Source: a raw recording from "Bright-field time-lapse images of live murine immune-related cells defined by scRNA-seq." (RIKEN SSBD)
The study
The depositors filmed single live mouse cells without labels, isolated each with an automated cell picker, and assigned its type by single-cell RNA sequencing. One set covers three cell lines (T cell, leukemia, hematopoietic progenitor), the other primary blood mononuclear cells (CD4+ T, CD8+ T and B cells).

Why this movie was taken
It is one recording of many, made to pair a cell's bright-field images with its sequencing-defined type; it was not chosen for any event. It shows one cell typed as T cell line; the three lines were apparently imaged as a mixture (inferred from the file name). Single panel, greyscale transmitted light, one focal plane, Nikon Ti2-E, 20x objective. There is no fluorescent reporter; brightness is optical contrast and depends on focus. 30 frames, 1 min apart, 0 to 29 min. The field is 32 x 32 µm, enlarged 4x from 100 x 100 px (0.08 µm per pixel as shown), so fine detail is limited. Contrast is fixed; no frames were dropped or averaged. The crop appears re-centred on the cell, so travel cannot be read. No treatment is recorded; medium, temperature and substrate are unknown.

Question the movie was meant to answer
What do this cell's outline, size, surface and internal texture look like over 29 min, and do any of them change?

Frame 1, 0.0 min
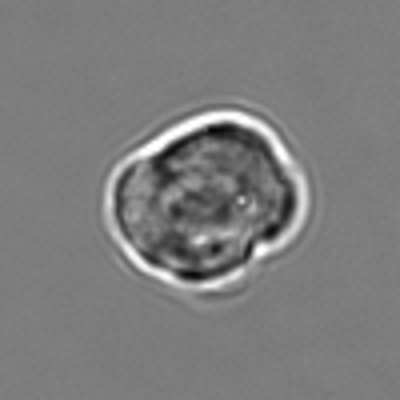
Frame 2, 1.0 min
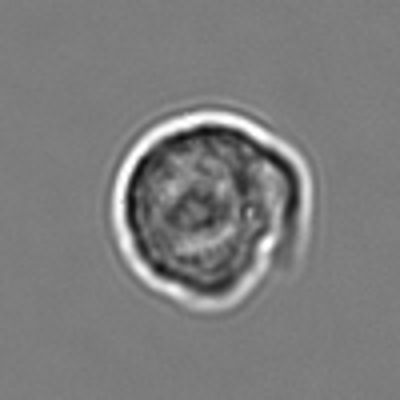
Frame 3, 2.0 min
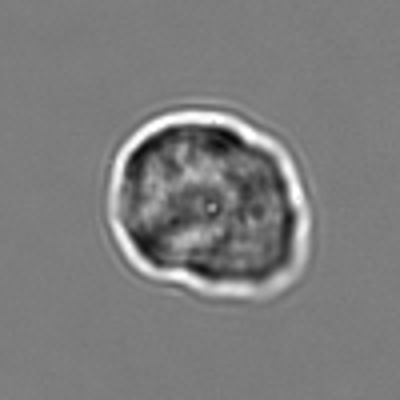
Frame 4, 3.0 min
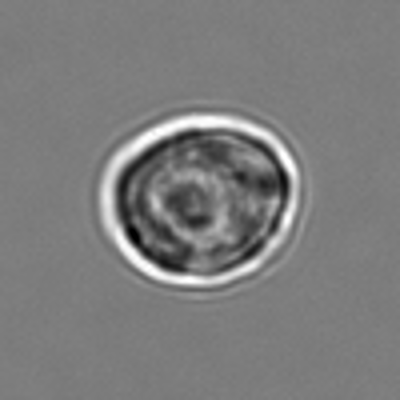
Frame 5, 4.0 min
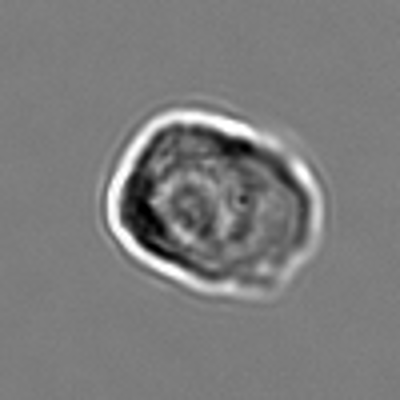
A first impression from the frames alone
Clefts and flaps keep returning to one flank while the opposite flank stays smooth; a second active end is added at 16 min. The notes describe early sites as wandering, but side by side the frames suggest a bias. The notch (0), overhanging flap (1), lobe (2, 4), step (6), point and sheet (8-9), notches (10-11) and cleft (15 min) all fall on one side or toward the adjoining end. The opposite flank keeps a strong, smooth margin through 16 min, apart from a small bud at 5 min. Tall protrusions then appear at a third end from 16 min, yet the first flank still shows a bulge (17), ragged edge (22), cleft (23), corner (25) and lobe (27). Inference: the cell may have a lasting cortical asymmetry, such as a rear-like or weakly attached region, with a second yielding end added later. Rolling from 19 to 22 min could break the identity of the sites.

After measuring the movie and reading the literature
T cell keeps reshaping one flank, then adds another
In one filmed T-line cell, 19 of 21 breaks in the margin during the first 16 one-minute frames lay on the lower and lower-right side, then a second site opened at the top while the first stayed active; the cause is untested and microscope optics may exaggerate the one-sidedness.

What cannot be settled comes first: with no label, one focal plane and no rotated dish, neither cause nor front/rear identity can be tested, and edge displacement did not survive the strictest time-block test (p=0.18).

What is seen, in one cell: in the first 16 frames, 19 of 21 breaks in the bright margin lie at 240-360 degrees and none at 60-240; they occur in 12 of the 16 frames. The share is 11/12 to 28/39 over four thresholds, and at the laxest ones the opposite side has a few breaks. Rim weakness and outline roughness cluster beyond shuffled angles, with five-minute blocks kept together. From 16 min the top goes from 0 to 8 breaks while the first side keeps 15 of 27. A scan free to choose sector and time lands on the top and on 16 min (p=0.013); the same scan finds nothing in 5 of 5 other movies. The second site is thus added in 1 of 6 cells, with a single precursor dip at 10 min.

Did the cell roll? Internal texture turns little over 7-15 min, though some peaks are weak. Registration fails at 16-17 and 19-20 min, so the same cortex cannot be followed later and a roll could have revealed the 'new' site.

The main caution is optical. Five of six cells have weaker rims toward the right half (all six p=0.057), calm frames of this cell are dimmer at lower right, and even the smooth progenitor's rim clusters statistically. Subtracting the calm-frame rim leaves weaker clustering (R 0.38), and subtracting the other cells' mean rim leaves it strong (R 0.69, blocks p=0.002). A fixed tilt cannot create the later site. Re-centring shifts the image without rotating it, and no averaging is recorded, so processing is an unlikely source.

Two of three other T-line cells have a strongly one-sided rim, only one with shape support; the third is ragged all round. Recovered crop motion shows almost no net travel and an unreplicated link to the active flank. 'Rear-like' is therefore unsupported.

The record gives acquisition only and no paper was found. The nearest result opened, PMC2808253, shows successive blebs from one membrane area in drug-treated T cells; intrinsic bleb polarity is also known. What remains is a counted single-cell case with no recorded treatment and an added site: a new case of a known kind. Next: rotate the dish by 180 degrees, image faster, and label ezrin/moesin and myosin II.

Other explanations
1. Fixed optical/lab-frame bias as the main cause of one-sidedness, about 25%. For: five of six cells have weak rims toward the right half (mean direction of those five 0 deg, but choosing them is post hoc, p=0.015; all six R=0.68, p=0.057); calm frames here are dimmer at lower right (74-86 against 105-117). Against: baseline controls above; visible notches and clefts; roughness agrees; the two plate-6 cells differ by about 80 deg.
2. Focus tilt of that flank, about 10%. For: blurred lower lobes at 12 and 15 min. Against: sharp notches or clefts at 0, 8 and 15 min.
3. Few long-lived protrusions, chance clustering, about 10%. For: edge displacement fails block tests; one cell, 12 frames with flank breaks. Against: rim and roughness survive 5-min blocks.
4. Leading edge rather than rear: cannot tell. Crop travel recovered from fixed background texture: path 50.5 um, net 0.8 um. Motion tracks the next frame's weak flank (r=0.28, p=0.0035), but this is 1 of 24 tests, 0 of 5 other movies repeat it, and plate6_31 gives the opposite sign for protrusion (r=-0.43, p=0.0035). Stage error is not excluded.
5. Cell roll at 16-17 min producing the 'second site': not excluded (registration peak 0.22).

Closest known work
Nearest, PMC2808253 (opened by keyword passages): in nocodazole-treated CCRF-CEM T cells and human T lymphoblasts, sequential blebs extend in one region of the membrane (legends to Movies S5 and S7: 'in the same area'). Same: repeated protrusion from one region of a T cell. Differs: drug-treated, on ICAM-1, seconds scale, no angular statistics in the passages read, no added second site. Left as new: one cell with no recorded treatment, with angular counts and an added site. 
PMC9763939 (opened by passages): two lymphoma lines protrude and oscillate about one spot; resembles the near-zero net travel, but B-lineage and confined. 
PMC4328143 (opened by passages): LPA-induced stable-bleb polarization in suspension without external gradients, zebrafish progenitors. 
PMC9337749 (opened by passages): review of polarized bleb placement and intrinsic cues. 
PMC5532237 (opened by passages): Dictyostelium blebs favour concave regions, so a notch might seed the next event. 
PMC7028084 (opened by passages): blebbing in Arp3-depleted T cells; no site recurrence in the passages read. 
PMC3305346 (abstract only): travelling curvature waves in amoebae.

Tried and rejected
- Outline solidity: insensitive, because the halo fills clefts.
- Whole-movie shape clustering: null, p=0.18 and 0.38; the two halves point different ways.
- Second-site addition as a general behaviour: rejected, 0 of 5 other movies.
- Optics-only account: weakened, not excluded.
- Interior shading dipole: small in all cells, uninformative.
- Stage jitter: not excluded; positions here are autocorrelated (0.65 at lag 1) and little correlated with the other plate-6 movie (0.27, -0.15), but a shared field or time is unknown.
- Whole-movie rotation tracking: reliable only over short lags.
- Raw-data handling: no duplicate frames (adjacent frames differ by 7-13 grey levels); background says no averaging and one fixed contrast. Re-centring is a translation and cannot create an angular bias about the cell's own centre. Enlargement is 4x bicubic, so fine detail is limited; white clips at 255, but breaks are scored at low rim values. One focal plane is a real limit. One frame per minute cannot separate successive blebs from one slow protrusion.

